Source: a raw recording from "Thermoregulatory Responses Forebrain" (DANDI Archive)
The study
Head-fixed larval zebrafish are imaged by two-photon microscopy, one plane at a time, while a laser warms them and the tail is tracked, to study thermoregulatory responses in the forebrain.

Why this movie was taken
It is one of many planes and fish recorded under random-wave heating, not chosen for its content. The larva is 5 days old, pigment-free (mitfa-/-), elavl3-H2B:GCaMP6s; vglut2a-mCherry. Plane 25 of 30, dorsal forebrain; neighbouring midbrain, autofluorescent skin and, at the sides, eyes may be included. Left: nuclear GCaMP6s (green, brightens slowly with activity) over a still mean mCherry image (magenta, glutamatergic neurons). Right: GCaMP6s rise above each pixel's 30th percentile, scaled for photon noise; speckle is noise, and edges can flash with movement. 150 frames cover 0-250 s, about 1.7 s each (4 raw frames averaged, then smoothed across neighbouring frames), so fast events are blurred. Original pixels 1 µm; panels resized; orientation may be rotated or mirrored. Motion and bleaching are uncorrected. Temperature (24.7-28.2 °C): 27.3 at 0 s, 25.3 at 24 s, 26.6 at 48 s, 24.8 at 96-100 s, 26.9 at 116 s, 28.1 at 140 s, 25.2 at 192 s, 27.5 at 228 s, 25.7 at 248 s. Tail movements: 120-121, 206, 210-211, 240 s.

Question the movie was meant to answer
Does neuronal activity in this plane vary with temperature or tail movements, and if so where and when?

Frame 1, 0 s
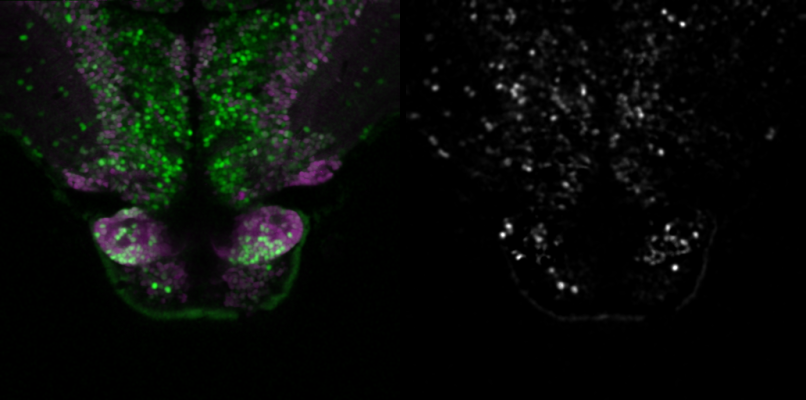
This plane cuts through the dorsal brain of a larval zebrafish. From their position and dense vglut2a label, the paired rounded nuclei are probably the habenulae. In front of them, just under the skin, lies a small cap of dorsal telencephalon. Behind them, two large fields of neurons flank the midline, probably mostly optic tectum, bordered laterally by cell-poor neuropil.

When a neuron fires, calcium enters through voltage-gated channels and reaches the nucleus, where GCaMP6s brightens and then fades over seconds, so each nucleus reports recent activity rather than single spikes. In other larval zebrafish work, heat signals from trigeminal sensory neurons reach hindbrain and forebrain circuits, where some cells track warmth and others cooling. The habenula relays sensory and internal-state signals to the interpeduncular nucleus and raphe, so it could link temperature to behaviour. The random heat wave tests which cells here follow temperature, and which follow swimming.

The fish starts warm, at 27.3 °C, with no recorded tail movement. Activity is already sparse and distributed: scattered nuclei in both habenulae, a few telencephalic cells and many midbrain cells sit above their own low baselines, while most bright nuclei do not. This could be warmth-driven or spontaneous; the coming cooling offers a first comparison.

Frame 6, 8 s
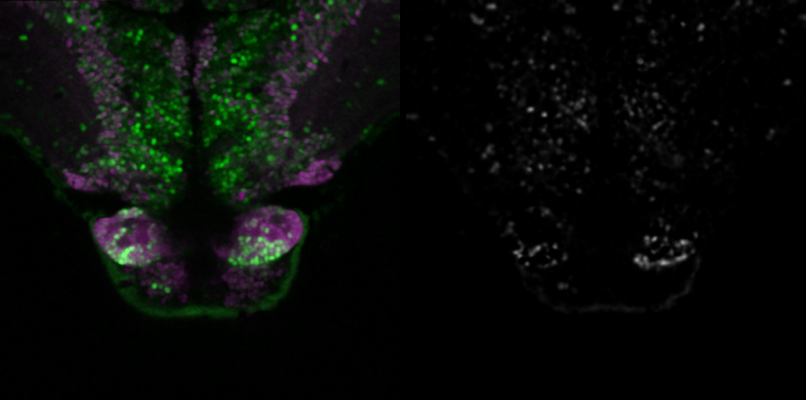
The midbrain quietens as the fish begins to cool, from 27.3 to 27.0 °C. Medial nuclei that were bright at 0 s dim together, and their summed fluorescence falls by about 8% within 8 s, as expected when firing stops and nuclear calcium clears. That firing began before the recording, so its cause is unknown; no tail movement is recorded, and so small a cooling is a weak explanation.

The habenulae appear to switch to different cells. The scattered nuclei active at 0 s fade between about 3 and 8 s, and a continuous band lights up along the telencephalic edge of one habenula at 7-8 s. Displacement probably explains much of this exchange: over the same seconds the skin outline moves inward at the front and both sides together, as it would if a shallower slice of the dome-shaped head came into focus. The band therefore cannot yet be read as cells recruited by cooling, although some habenular firing may be mixed in. The bright telencephalic pair dims one cell after the other, perhaps for the same reason. Later cooling phases must separate the two.

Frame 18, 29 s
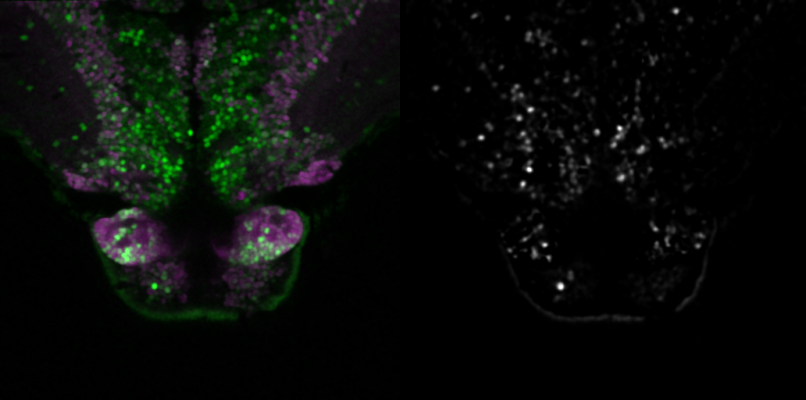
A few neurons follow the first cold turn (25.3 °C at 24 s), but most of the habenular brightening around it comes from displacement. In one habenula a lateral nucleus stays bright from 13 to 25 s while the skin outline moves out and then in again, and it has largely faded by 29 s as the fish rewarms to 25.7 °C (28 s). A midbrain nucleus near the midline climbs from 12 to 25 s and then drops too. Such changes in place suit cooling-driven firing, and no swimming is recorded, although one trough cannot exclude spontaneous activity.

The habenulae as a whole are brightest at about 22 s, when the outline is drawn inward, and dimmest near 29 s, when it is widest. The edge band fades by 12 s and returns at 22 s in the same way, so it reflects which slice of tissue is in focus more than firing.

Other midbrain neurons near the midline rise at 22-25 s; by 29 s a partly different, more lateral group is bright on one side. With the outline at its widest then, refocusing probably contributes. Two telencephalic cells alternate abruptly after 18 s, which may also reflect shifting focus.

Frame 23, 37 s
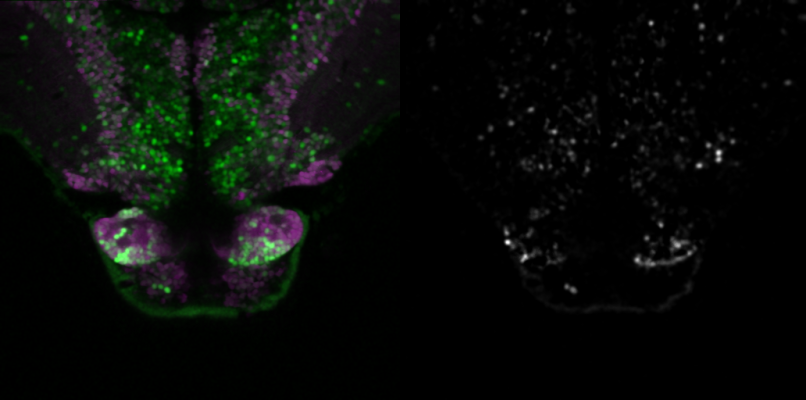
A set of neurons fires around a brief warm turn: the fish reached 26.0 °C at 32 s and has already cooled to 25.6 °C by 36 s. Single midbrain nuclei, one in the lateral field nearer the habenulae and others far from them, begin to rise during the rewarming, peak at 34-35 s and start to fade. In one habenula a central nucleus brightens at 32-34 s; in the other, a nucleus at the lateral margin peaks at about 35 s. No swimming is recorded, and a lag of a few seconds is what nuclear calcium would add, so warming is a plausible drive. Firing that comes and goes spontaneously is still possible after one such turn.

The band along the telencephalic edge of the first habenula builds from 32 to 37 s as the skin outline moves inward again, so displacement explains it better than recruitment. The telencephalic cells alternate at 32 s during the same shift.

In the midbrain, most nuclei bright at 29 s decay over several seconds, as calcium clears. A compact lateral cluster on the opposite side rises by 35 s and is still bright, suggesting local co-activation that outlasts the warm turn.

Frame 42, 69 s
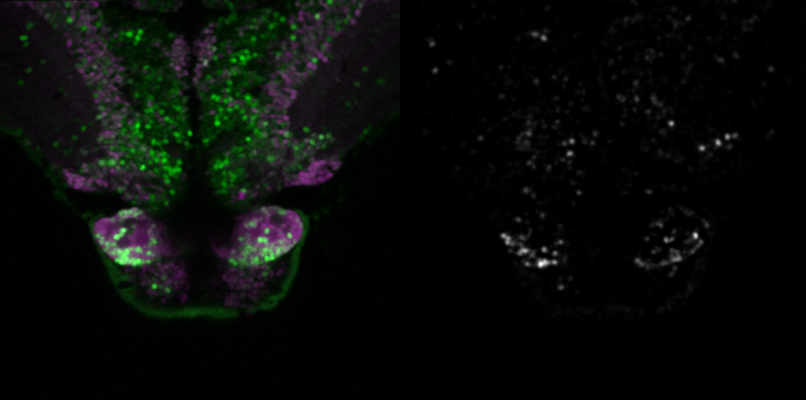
The neurons that fired at 34 s fire again at the warm turn near 48-52 s (26.6 °C), which makes warming a more likely drive. The same lateral midbrain nucleus, others far from the habenulae and the central nucleus of one habenula peak at 49-52 s. The lateral midbrain nucleus is quiet by 60 s although the fish is still at 26.3 °C, so it appears to follow rising temperature more than temperature itself. No swimming is recorded.

A lateral habenular nucleus behaves in the opposite way: it is dark at 49 s and bright by 69 s, as the fish cools to 25.9 °C, as it was before the 24 s trough. Much of the remaining habenular change is less secure. The overall brightening at 50-54 s and the flare of the skin come as the outline moves inward, and the thin edge band again suggests displaced tissue. The dimming of the telencephalic cells at 54 s fits the same shift.

The midbrain as a whole is sparse by 59-64 s. At 69 s a row brightens at roughly the site of the lateral cluster seen at 37 s, probably a locally connected group firing intermittently.

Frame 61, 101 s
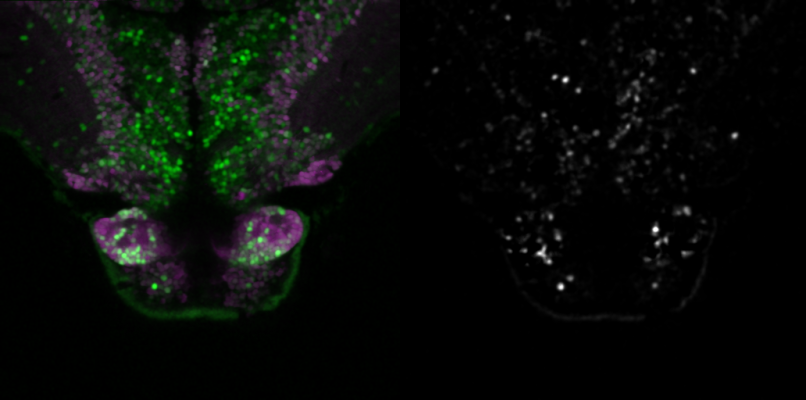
Habenular and midbrain neurons become more active as the fish cools to its coldest point so far (24.8 °C at 96-100 s). In the habenula with the thin band, a medial nucleus brightens between 84 and 91 s and stays bright to 101 s, while a small group nearer the midbrain also rises. The midbrain nucleus near the midline that climbed before the 24 s trough climbs again and peaks at 97-99 s. Many medial midbrain neurons brighten modestly by 96-101 s, more on one side. No swimming is recorded, and the skin outline hardly moves between 86 and 99 s, so displacement explains this rise poorly. Cooling is the more plausible drive, though some of the activity may be spontaneous.

The warming-active nuclei do the reverse: they rise weakly around the small warm turn at 80 s (26.4 °C) and are silent by 96 s.

The other habenula keeps an active cluster near its telencephalic edge throughout, though its brightest cells change, so part of its firing looks ongoing rather than locked to the trough. The thin band returns at 91-96 s and fades by 101 s, probably through a small tissue shift. The lateral midbrain row is largely gone by 79 s.

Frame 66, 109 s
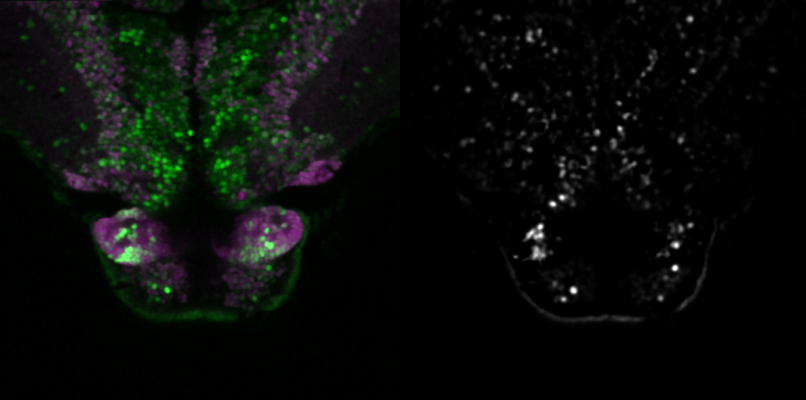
Neurons exchange roles as the fish rewarms from its cold trough, from 24.8 °C at 100 s to 25.7 °C at 108 s. In the thin-band habenula, the medial nucleus that was bright in the cold fades between 102 and 106 s, while more central and lateral nuclei rise by 107 s. In the other habenula, the cluster near the telencephalic edge strengthens and spreads toward its centre. In the midbrain, two nuclei at the anterior margin rise from 104 s, and the lateral nucleus that peaked at earlier warm turns is climbing again. Cold-active cells falling silent as warming-active cells fire would look like this, and no swimming is recorded.

The brain is also clearly moving through the focal plane. The skin outline expands at the front and both sides to its widest so far at 107-109 s, a telencephalic patch appears, and one telencephalic nucleus replaces its neighbour. Part of the habenular exchange, especially the abrupt changes at 104-107 s, probably brings different cells into view.

In the midbrain, the broad trough activity on one side thins, while small groups flanking the midline nearer the habenulae brighten. Only cells that repeat this across turns at different depths can be called temperature-driven.

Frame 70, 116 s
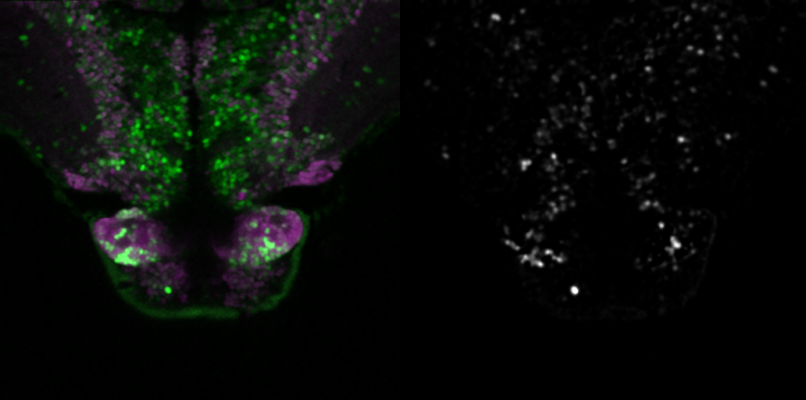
Warming-active neurons reach another peak as the fish comes to 26.9 °C (116 s). The lateral midbrain nucleus and others far from the habenulae peak at 112-117 s, as they did at the warm turns near 32, 48 and 80 s. The skin outline is back near its middle position by 116 s and was drawn inward at the 34 and 49 s peaks, so one depth cannot account for all of them. Repeated firing with warming is now the better reading. No swimming is recorded yet.

In the habenulae, a central-to-lateral nucleus in one stays bright throughout and is joined by neighbours by 114-116 s; it too rose at the earlier warm turns. In the other, central nuclei fade by 112 s, while activity along the telencephalic edge extends medially and a small group appears at the lateral margin. Much of that exchange falls at 111-112 s, as the outline moves back inward, so displacement probably contributes.

The two anterior midbrain nuclei that rose from 104 s dim before the temperature peak, as cells that follow the rate of warming would, though the returning outline may add to the change. A small lateral group on the same side replaces them as the brightest there. One telencephalic nucleus stays bright despite the fading skin, which suggests sustained firing.

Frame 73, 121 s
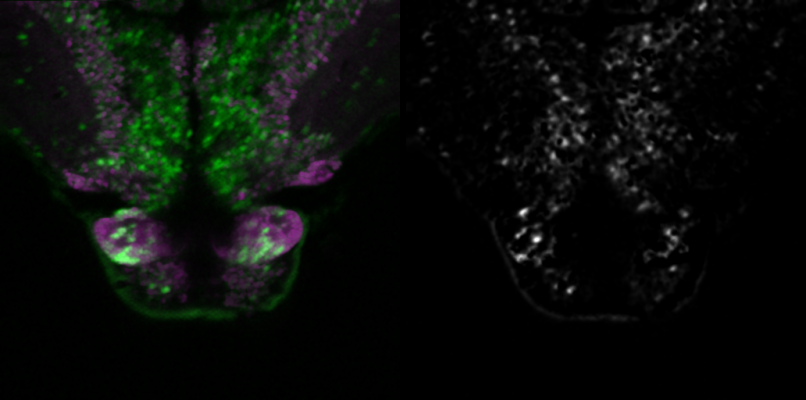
The larva makes its first recorded tail movement (120-121 s) just after the temperature turns down from 26.9 °C (116 s) to 26.4 °C (120 s), and medial midbrain neurons on both sides begin to fire with it. Their summed fluorescence is already about 20% up at 121 s. Shifting tissue within the plane would redistribute light rather than add this much, and the larger depth shifts earlier hardly changed the total, so firing is the main cause. Motor-copy signals, sensory feedback or arousal could drive it. In other larval zebrafish work heating increases swimming, but this bout follows the warm peak, and one bout cannot show its trigger.

The movement also distorts the image. At 121 s the signal forms a mesh around dark, nucleus-sized holes and the nuclei smear; H2B-GCaMP6s is confined to nuclei, so light between them means that nuclei have been displaced. The skin edge flashes too. The weaker mesh at 119 s is probably the same event spread by frame smoothing.

The bright telencephalic nucleus fades while dimmer neighbours appear, fitting a shift. In one habenula, a central nucleus and another near the midbrain edge brighten from 119 s. Signal that outlasts the movement and decays slowly would show how much is firing.

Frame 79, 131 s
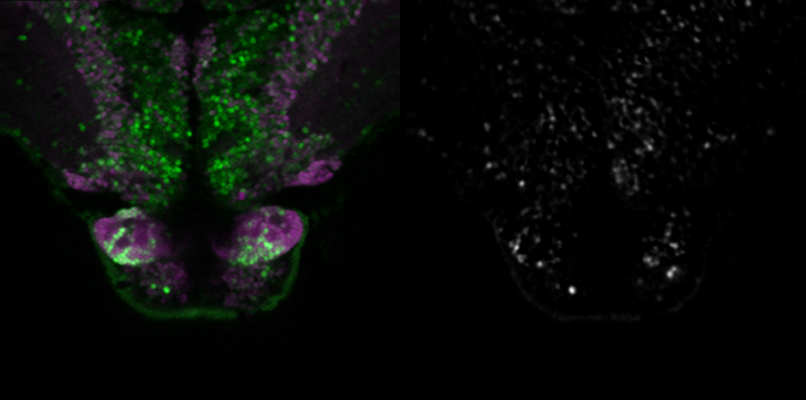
Medial midbrain neurons fire strongly around the swim and then fall silent. Nuclei on both sides are sharp and brightest at 122-124 s, just after the tail stops, when their summed fluorescence is about 30% up; it halves by about 128 s and is almost back to its level before the swim by 131 s. That timing suits nuclear calcium that builds during a brief burst and clears over seconds. The fish cools to 25.9 °C at 124 s and is rewarming by 131 s, so a response to cooling could be mixed in, but nothing of this size accompanied the steeper or longer coolings before it. Motor-copy signals, sensory feedback or arousal are the likelier drives.

Displacement adds to the pattern: the tissue jumps sideways with the swim and drifts back over the next seconds, leaving rims around dark nuclei. A discrete nucleus at the anterolateral midbrain margin, which appears at 124 s, peaks at 126-128 s and fades, is firmer evidence of firing.

The cooling-active nuclei near the midbrain midline and in the lateral habenula also rise at about 126 s, following the cool turn as before. In one habenula the central nucleus outlasts the swim and fades by 131 s, which fits swim-related activity. One telencephalic nucleus stays bright as its neighbour dims.

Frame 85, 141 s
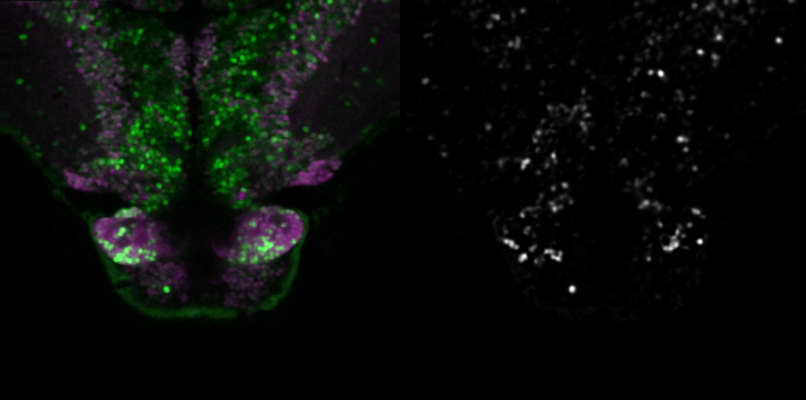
Warming-active neurons peak once more as the fish reaches its warmest point (28.1 °C at 140 s), while the swim-related activity has finished decaying. From about 134 s, discrete midbrain nuclei farther from the midline and from the habenulae brighten and hold through 141 s, more on one side. Several are the same nuclei that peaked near the warm turns at 32, 48, 80 and 116 s. With no tail movement since 121 s, this repetition makes warming the likely drive of these cells, though others may be firing spontaneously or after arousal. Their responses are only modestly larger than at 34 s, when the fish reached only 26.0 °C, so they do not simply report absolute temperature.

In one habenula a lateral nucleus appears at 136 s and stays bright, beside the central nucleus that also rose at earlier warm turns; in the other, cells along the telencephalic edge and lateral margin strengthen.

The medial midbrain signal is thin by 134-136 s. The skin edge fades during this exchange and a habenular crescent hugs a dark nucleus, so settling tissue probably contributes. One telencephalic nucleus nevertheless stays bright throughout. The midline midbrain and lateral habenular nuclei that fired in the cold are dark.

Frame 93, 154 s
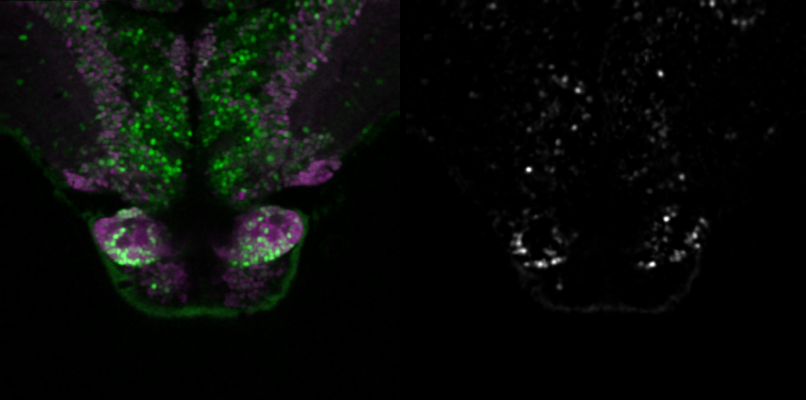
Warming-active neurons fall silent and cooling-active ones take over as the fish cools from 28.0 °C (144 s) to 26.6 °C (152 s). Most of the scattered midbrain nuclei that were bright at 141 s, including those that marked earlier warm turns, fade by 149-154 s. A lateral habenular nucleus peaks at about 151 s and a midbrain nucleus near the midline at 154 s, as at earlier cold turns. No swimming is recorded, so the two groups behave as opponents tied to the direction of temperature change. The medial midbrain does not surge in this fast cooling, which supports linking its 122-124 s surge to the swim.

Not every cell fits. One nucleus far from the habenulae holds until 149 s and is dimmer by 154 s; another, nearer them, is newly bright at 153 s.

Displacement still shapes the rest. At 143-146 s the skin outline moves inward, the telencephalic nucleus drops abruptly, and one habenula loses its crescent and the nucleus that lit at 136 s. Cells along its lateral and telencephalic margins replace them. A discrete nucleus toward its midbrain side rises from 146 to 154 s while the outline is nearly steady, so firing is likely there. The other habenula's telencephalic edge remains active.

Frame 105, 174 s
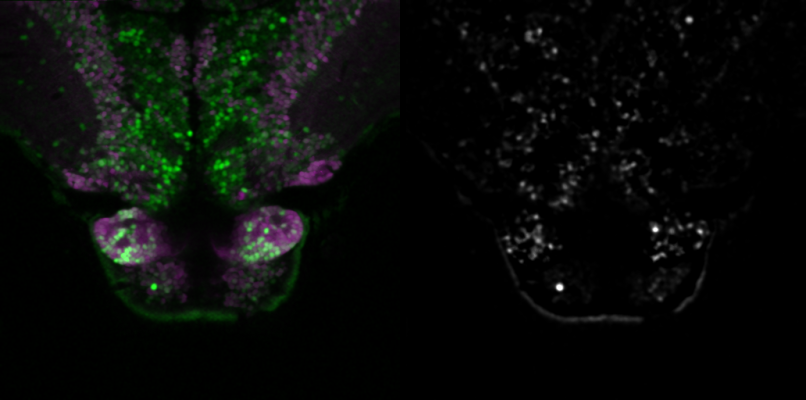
Cooling-active neurons fire at a cold turn (25.4 °C at 168 s), and by 174 s the fish is rewarming. The midline midbrain nucleus and a lateral habenular nucleus peak at about 169 s, and the medial habenular nucleus that was bright in the 96-100 s trough returns by 171 s. No swimming is recorded, and this repetition supports cooling as their drive.

Most of the other change is the brain moving through the focal plane. The skin outline is drawn far inward at 161-164 s, when both habenulae and their edge bands look brightest, and by 174 s it has swung to nearly its widest. As it does so, the bands break up, cells flanking the midline near the habenulae brighten on both sides, a telencephalic patch appears on one side, and the telencephalic nucleus returns. These patterns resemble those at 107-109 s, when the outline was similarly wide, so they cannot be read simply as firing. Early warming-driven activity may be mixed in.

The discrete nucleus noted at 154 s stays bright through 164 s before a neighbour, the medial cold-active one, overtakes it. One midbrain nucleus fades gradually by 161 s, as calcium clearance predicts. The nucleus far from the habenulae persists until about 168 s through both warm and cool phases, so it does not follow temperature.

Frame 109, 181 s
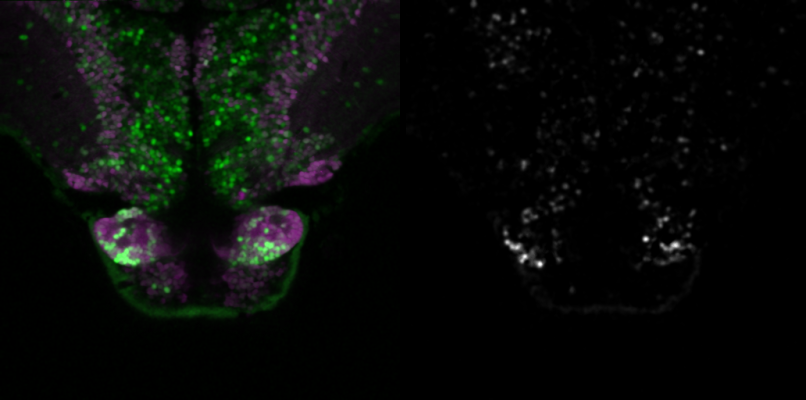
Warming-active neurons fire again as the fish passes a warm turn (26.3 °C at 180 s). In one habenula, a compact central group starts rising by 176 s and stays bright; its nucleus also rose at earlier warm turns. The lateral midbrain nucleus peaks at about 181 s, and a loose midbrain group far from the habenulae brightens on one side, including a nucleus that peaked at earlier warm turns. The cooling-active nuclei near the midbrain midline and in the lateral habenula are dark. No swimming is recorded, so warming is the likely drive of these cells.

The brain also shifts back through the focal plane. Between 176 and 180 s the skin outline moves inward from its wide position, the telencephalic nucleus nearly vanishes beside a dim neighbour, and midbrain nuclei flanking the midline near the habenulae fade on both sides. Nuclear calcium usually clears more slowly than that telencephalic loss, so refocusing probably dominates there.

In the other habenula, the central network gives way to the familiar band along the telencephalic and lateral edges as the outline is drawn in, another exchange that displacement explains. In the first, one medial nucleus replaces another over the same seconds, so refocusing may contribute there too.

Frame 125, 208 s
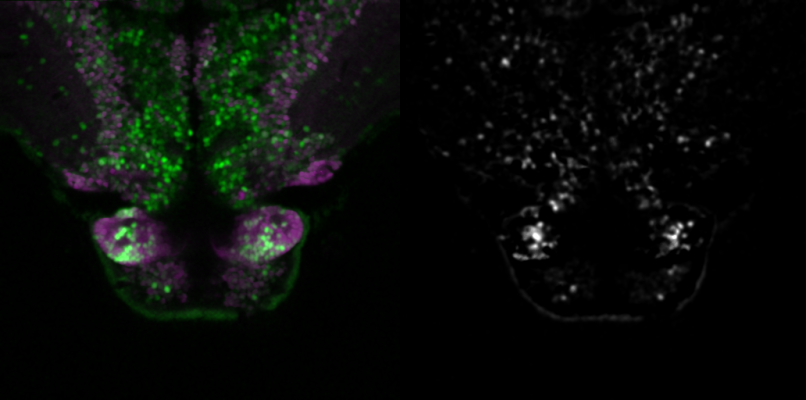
The larva swims again at 206 s, close to a warm turn (26.8 °C at 208 s), and central cells in both habenulae brighten together. They are already rising at 205-206 s and are strong at 208 s. The skin outline is expanding then, and earlier expansions made the habenulae look dimmer, so this rise runs against the usual effect of displacement and probably includes firing. Motor-copy signals, arousal or warming could drive it, and warming-active midbrain nuclei also peak at 208 s. Midbrain cells flanking the midline nearby brighten too, but similar cells appeared at 174 s with a wide outline and no swim. Much of the midbrain signal is stretched into filaments, so tissue movement also contributes.

Before the swim, the 25.2 °C trough (192 s) brings back the cooling-active nuclei. The lateral and medial habenular ones and the midline midbrain one are bright at 190-195 s and dimmer by 200 s. The medial midbrain as a whole rises only modestly at 186-190 s and is sparse at 195 s, so cold recruits particular cells rather than the whole field.

The habenular edge band breaks up and returns while skin stays faint, so skin brightness alone is an incomplete guide to displacement. One telencephalic nucleus gives way to its neighbour between 190 and 200 s, through firing or refocusing.

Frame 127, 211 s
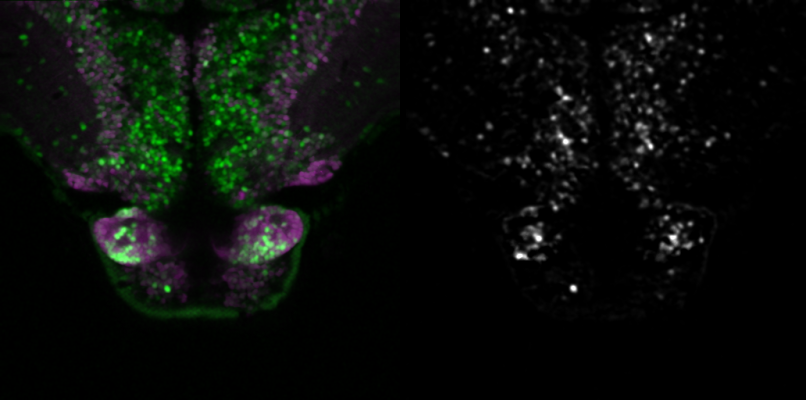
Medial midbrain neurons on both sides fire strongly as the larva swims again (210-211 s), with the temperature near the top of its turn (26.7 °C at 212 s). Their summed fluorescence climbs from about 5% to about 20% above its usual level between 208 and 211 s. Nuclei farther from the habenulae strengthen most, and the brightest are compact rather than stretched into filaments. This resembles the surge after the 121 s swim, making a swim-related response more plausible. The rise is already under way at 210 s, so it may combine this bout with a delayed response to the one at 206 s. The earlier warm turns without swims, at 140 and 180 s, brought no comparable medial surge, so warming alone is unlikely.

The brain is also moving back in depth: the skin outline returns to its middle position, the telencephalic patch fades, and one telencephalic nucleus brightens as its neighbour disappears. Other moments with the outline in that position had far less midbrain signal, so refocusing does not explain the surge.

Central habenular neurons dim modestly in place in one habenula and largely persist in the other, which supports real firing at 208 s. Midbrain cells nearest the first habenula also dim, so the midbrain does not rise as one population.

